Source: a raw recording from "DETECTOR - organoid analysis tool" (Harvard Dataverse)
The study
The authors work on prime editing of CFTR mutations in cells from people with cystic fibrosis (CF), and built machine-learning models to analyse how organoids respond in the forskolin-induced swelling assay. Forskolin raises cAMP, which opens CFTR channels if they are functional; fluid then enters the organoid lumen, so organoid size is the readout.

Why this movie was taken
It is one of many image series collected to train the analysis models, in an experiment labelled PE (inferred: prime editing). Living human organoids from one CF donor (intestinal/rectal origin inferred) are seen in greyscale low-magnification brightfield, without fluorescent markers, in a single 512 x 512 px field. CFTR genotype, editing, drug treatment, forskolin dose and pixel size are not recorded. The file has six frames, time indices t0 to t5, but only frames 1, 2 and 6 hold images; frames 3 to 5 are black and mean missing data. Real times are not recorded; the authors' protocol suggests 10 min steps, about 0 to 50 min, with forskolin added at about 0 min. Contrast is fixed; there is no registration or illumination correction.

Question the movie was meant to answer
Does the size or appearance of the organoids change over time after forskolin, and if so, in which organoids and by how much?

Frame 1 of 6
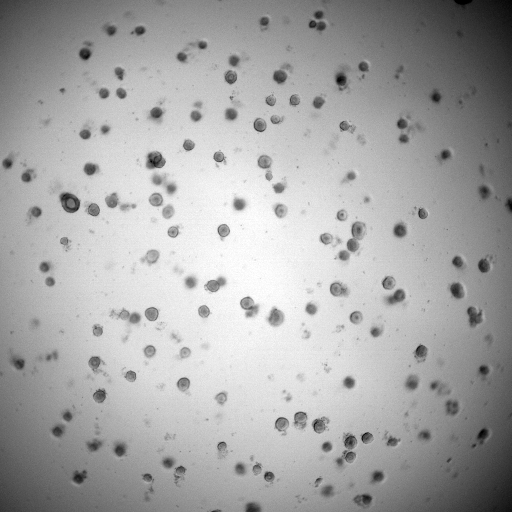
Each small sphere is a closed epithelium grown from the donor's cells, probably rectal, and suspended at various depths, presumably in a gel matrix. In intestinal organoids generally, the apical membrane faces a sealed lumen and carries CFTR. Forskolin activates adenylyl cyclase, and the resulting cAMP drives PKA to phosphorylate CFTR. If the channel is present and can open, chloride and bicarbonate leave through it, sodium follows, and osmotic water inflates the lumen, stretching the wall. Swelling therefore reports CFTR function across the whole epithelium, and the assay asks whether any of these organoids, possibly prime-edited, can secrete.

At this presumed baseline, most organoids are small, round and compact. Many in focus show only a small central spot or faint inner ring, probably a narrow lumen, which fits little accumulated fluid. That is usual for CF organoids with poor CFTR function, but young or freshly replated organoids can look the same, so genotype or editing cannot be read from it. One larger organoid stands out, with a thick, dark wall around an open lumen, so it already holds fluid or is more mature. Ragged clumps beside several organoids are probably shed or dying cells. This frame sets the reference size; response can only be judged from later ones.

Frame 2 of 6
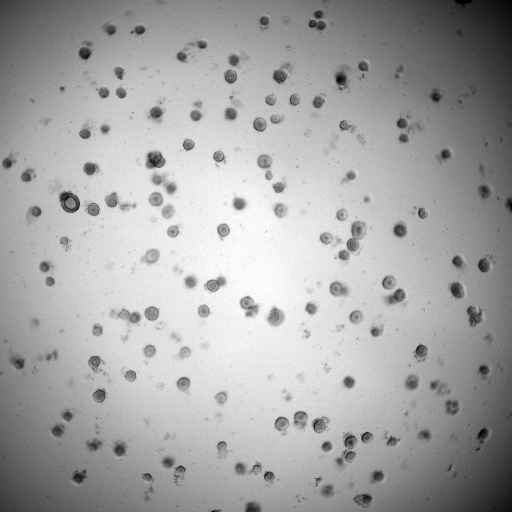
The one thick-walled organoid is probably secreting fluid into its lumen: the clear cavity is visibly wider and rounder than at baseline, and the surrounding epithelium looks thinner. Its outer outline has barely grown, which is what geometry predicts early on. A small cavity inside a thick wall can gain much of its own volume while adding only a few percent to the outer diameter, as the cells flatten to cover a larger inner surface. If forskolin is present, this would fit apical anion secretion through working CFTR, perhaps in a corrected organoid, though nothing here shows its genotype. A slight focus change, which sharpens several neighbours, could also exaggerate the wider lumen.

The other organoids keep essentially the same size and compact form, with narrow central spots and no clear wall stretching. Little net fluid has entered them so far, which fits weak CFTR function, but one interval, probably about 10 min, is too short to call them non-responders.

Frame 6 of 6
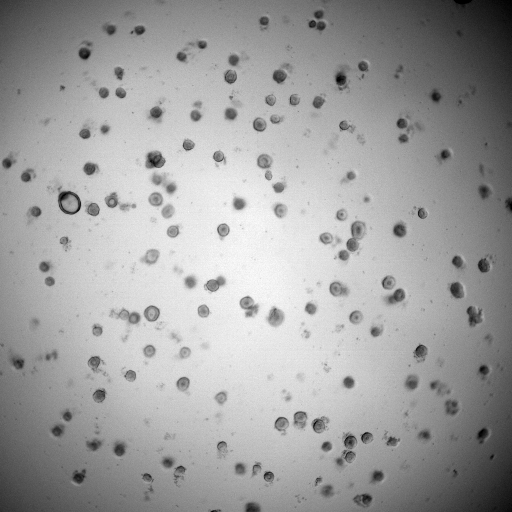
The thick-walled organoid has kept pumping fluid into its lumen, and the swelling now reaches its outer surface: diameter is up roughly 15% since frame 2, so outlined area is up about a third. The lumen has grown far more, perhaps threefold in volume if spherical, while the wall has thinned to a narrow rim. That fits existing cells flattening around trapped fluid, with little need for new tissue, and makes a focus artefact unlikely. A thick dark patch remains on one side, perhaps less-stretched cells.

A few neighbours now show a clearer, wider lumen with little or no outer growth, probably weaker secretion. Most organoids remain compact, which strengthens the non-responder reading over the presumed 50 min.

One strong responder among many fits rare CFTR correction, with its open baseline lumen perhaps reflecting working channels already, but this is a guess without genotype or an unstimulated control. The missing frames hide whether swelling was steady or had plateaued.

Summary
Each organoid is a sealed epithelium, probably rectal, whose apical surface lines a lumen. In intestinal organoids, forskolin raises cAMP, PKA then opens functional CFTR, and anion secretion draws sodium and water into the lumen. At frame 1 (presumed 0 min), most of the roughly hundred organoids were compact with little visible lumen, while one was larger, with a thick wall around an open cavity. By frame 2 (about 10 min), that organoid's lumen had widened while its outline barely changed, probably because its wall was thinning around new fluid. By frame 6 (about 50 min), the lumen nearly filled it, the wall was a narrow rim, and its outer diameter was about 18% above baseline. A second organoid, compact at baseline, had by then opened a clear lumen and grown about 14% in diameter. At least two others, including a close neighbour of the first, gained a clearer lumen without outer growth. Most did not change. CFTR-dependent secretion is the likely mechanism, but the movie shows only fluid-like filling, not the channel.

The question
Partly answered. Two organoids clearly swelled between frames 1 and 6: the thick-walled one by about 40% in outlined area and a smaller one by about 30%, mostly after frame 2, though the first had already widened its lumen in frame 2. At least two others changed mainly in appearance, with a clearer lumen in frame 6 and no measurable size increase. Most stayed the same size (median change about 1%), so this field as a whole responded little. Frames 1, 2 and 6 show this; the missing frames 3 to 5 hide the time course and any plateau. Without genotype, treatment records or an unstimulated control, the swelling cannot be assigned to forskolin, CFTR or editing.

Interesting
First, the organoids that opened a lumen without growing outward suggest that outline area misses weak secretion. In the strongest responder, simple sphere or ellipsoid geometry lets lumen filling explain most of the gain in total volume, about two-thirds to three-quarters. The rest could be lumen hidden by blur and the dark patch, or swelling of the cells, so constant tissue volume is plausible but not shown. Confidence is moderate. Confocal imaging with a membrane dye could measure lumen and wall separately.

Second, the strongest responder already had the largest open lumen, but the second had no clear one at baseline, so a pre-opened lumen is not needed for swelling. Different levels of CFTR function, possibly after correction, could explain this, but so could maturity or another secretory route. Confidence is low with two organoids. A CFTR inhibitor, a no-forskolin control and sequencing of picked organoids would separate these.

Third, the strongest responder kept a thick dark patch while the rest of its wall thinned. Stiffer or crowded cells, a bud, or attached dead cells could cause this. That the patch persists is fairly certain; its cause is not. Actin, nuclear and viability staining would distinguish them.

